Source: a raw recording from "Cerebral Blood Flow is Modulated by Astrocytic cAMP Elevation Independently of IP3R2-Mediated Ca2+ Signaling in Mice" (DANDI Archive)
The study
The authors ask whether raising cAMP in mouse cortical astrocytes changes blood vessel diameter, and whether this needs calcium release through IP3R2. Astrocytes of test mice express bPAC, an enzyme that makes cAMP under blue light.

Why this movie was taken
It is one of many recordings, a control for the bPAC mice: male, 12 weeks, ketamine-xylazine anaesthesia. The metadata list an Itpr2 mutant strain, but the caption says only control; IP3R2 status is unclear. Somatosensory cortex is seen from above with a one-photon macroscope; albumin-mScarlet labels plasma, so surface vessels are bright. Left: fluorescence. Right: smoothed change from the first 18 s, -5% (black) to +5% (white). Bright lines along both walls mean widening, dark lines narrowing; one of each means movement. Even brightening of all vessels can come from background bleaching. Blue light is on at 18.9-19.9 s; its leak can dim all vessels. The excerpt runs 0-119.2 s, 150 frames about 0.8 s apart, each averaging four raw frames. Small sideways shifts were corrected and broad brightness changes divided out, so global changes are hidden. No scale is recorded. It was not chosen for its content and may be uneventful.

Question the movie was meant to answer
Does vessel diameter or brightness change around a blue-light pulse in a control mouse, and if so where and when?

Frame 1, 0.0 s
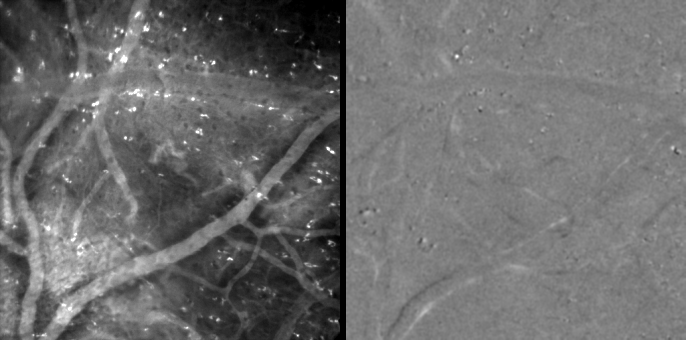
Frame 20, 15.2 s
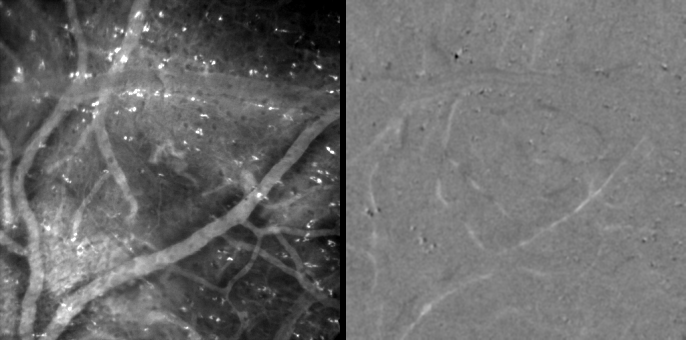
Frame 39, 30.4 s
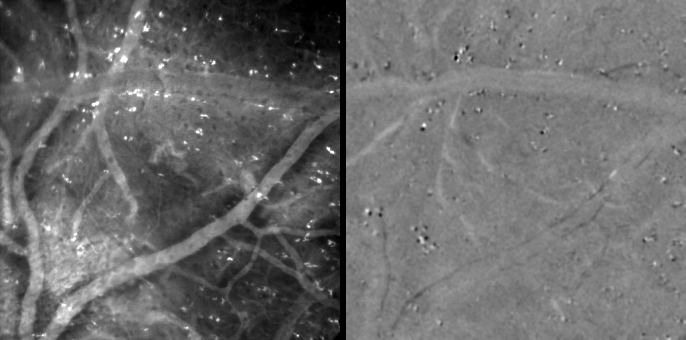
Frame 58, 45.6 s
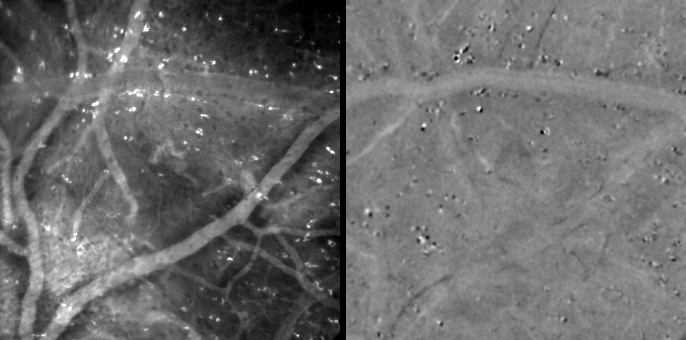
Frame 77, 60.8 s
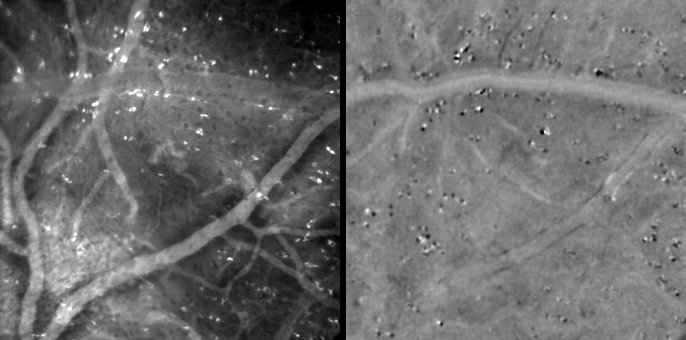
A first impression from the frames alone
Opposite-sign plasma streams run along the two walls of the dural vein and swap sign within about 7 s, before the light. Seen: a tributary on the side of the later-filling loops is dark at 3.2 s and the dural margin on that side is dark at 3.2-6.4 s, while at 6.4 s the opposite tributary and margin are bright. At 13.6 s the pattern is reversed: the first margin is bright, and the opposite tributary and margin are dark. Each stream stays on its own side for a long distance past the confluence. Known: venous blood from different tributaries can remain as unmixed laminar streams. Inference: the red-cell fraction arriving from the two sides fluctuates roughly in antiphase, and the persistence of streams on one side of the confluences gives the flow direction. Only one clear swap is seen, so antiphase may be coincidence, and signs are relative to the mean of this same period.

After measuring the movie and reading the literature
Blood from side branches stays in unmixed ribbons
In a large vein seen over a mouse's cortex, brightness changes in several side branches carry on as narrow ribbons along the wall they entered, and once, for about 5 seconds, one branch darkened while two neighbours on the same side brightened; the opposite wall did not clearly take part.

What speaks against the finding comes first. The reader saw both walls of a broad vein swap sign within about 7 s. Compared with later windows, the lower wall's change is ordinary (z=1.2 and 0.4), while the upper wall's is not (z=-12.8 and -4.8). So one wall changed, not two. Upper and lower margins are opposed in the first 20 s (-0.64), not in the next three windows, and again at -0.59 and -0.53 at the end, where the background division contaminates the signal. In three other movies none of 18 windows is below -0.05.

What happened on the upper side is clear. For about 5 s before the blue light, the upper-left tributary darkened by 1.35% and its ribbon along the upper wall darkened with it. Two of four same-side neighbours brightened strongly (z 8.5 and 4.0), two did not (z 1.5 and 0.0). It is one event in one mouse; these two branches are not opposed later.

The stream reading holds better than the swap. Correlation with a tributary draws a narrow ribbon along the wall it entered. A test asking whether a tributary explains its own side downstream, beyond what that side already carried upstream, passes at 5 of 7 confluences here and 5 of 8 in three other mice, 10 of 15 in all. Requiring a raw correlation of 0.25 as well leaves 6 of 15, at least one in each of four movies. Five sites fail. After 20 s the upper-left tributary itself fails, so its ribbon rests on the early event. A reported inward push of that ribbon by the next tributary is only about 1 px on a hand-traced line. Movies 164 and 168 had no site measured.

Could processing have made it? Puncta do not move. Averaging four raw frames hides stream delay, so flow direction is inferred only. Dividing out broad brightness makes wide halos, not narrow one-sided ribbons, but it can feed the weak lower-wall signal. Referring everything to the first 18 s forces part of an early-bright, late-dark pattern; comparison with later windows shows the upper dip is real. The excerpt holds one such event.

Seen: brightness ribbons and one upper-side event. Untested: that darker plasma signal means more red cells, and that branches exchanged cells upstream, outside the frame. Calibre change in the tributaries is not excluded.

Nearest opened paper: PMC6750893, where sister capillary branches show negatively correlated velocities through alternating red cells. Unmixed venous streams are known physiology. New is only the setting. The record does not mention it, and the source text could not be read. A faster recording with red-cell label and upstream branches in view would decide.

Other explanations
1) Sideways motion of the dural layer (<0.03): puncta above and below move 0.04 px or less, with a working injected-shift control. 2) Wall or calibre change (about 0.08): the whole tributary and a long one-sided ribbon change, but a small calibre change in the tributaries is not excluded, and the 1 px inward shift is too weak to settle it. 3) Halo from dividing out broad brightness (about 0.05 for the streams, which are narrow; about 0.3 for the weak lower-margin brightening; likely part of the negative values after 95 s). Background slopes on the upper margin in the first 24 frames are -0.16 to +0.04; partialling out nearby background leaves -0.69 early. An off-vessel strip above showed +0.14% (z=2.2) during the event, far below the tributary changes. 4) Reference window: deviations sum to about zero over 0-18 s, so part of early-bright/late-dark is forced. Contrasts bracketing the event, compared with later windows, do not depend on that for the dip. Early brightness of UT1 over later baseline is only about +0.4%. 5) Coincidence of independent tributaries for left-right opposition (about 0.6) and for same-side opposition (about 0.35). 6) Blue light: excluded, the event ends before 18.9 s.

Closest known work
PMC6750893 (opened, passages) is nearest: mouse cortex, in vivo and simulated; an example diverging capillary bifurcation has negatively correlated outflow velocities attributed to alternating red-cell distribution. Same: reciprocal neighbours. Differs: velocity, capillaries, no streams. PMC4065105 (opened, passages): microchannel; hematocrit skewed to one side affects the next bifurcation; in vitro, diverging. PMC4735796 (opened, passages): simulated converging bifurcation, two velocity peaks and a cell-free region after the confluence; no composition changes. PMC9270315 (opened, passages): model of self-sustained flow oscillations; here one aperiodic event. PMC4605724 (opened, passages): laser speckle in venules; the passages returned say nothing on streams. Laminar filling of retinal veins is textbook knowledge recalled; a search returned no paper on it. Left as new: only the setting, namely steady plasma label at low power showing ribbons in a large surface vein, plus one same-side exchange-like event.

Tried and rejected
Left-right swap: the lower margin is not beyond usual fluctuation (z 1.2 and 0.4) and the antiphase does not repeat. Motion: rejected. Halo: small early, relevant after 95 s. Stream delay: not resolvable. Every tributary forming a ribbon: rejected, 5 of 15 sites fail. UT1 ribbon outside the early event: a check found r=0.32 after 20 s at x150-210, but at x125-150 the test gives -0.03. Joint regression map: suggestive; the 2 px inward shift read from it shrank to about 1 px on re-measurement. LT1 versus the diagonal as source of the early lower signal: not separable. The left panel matching the right (r=1.0) is not independent evidence.

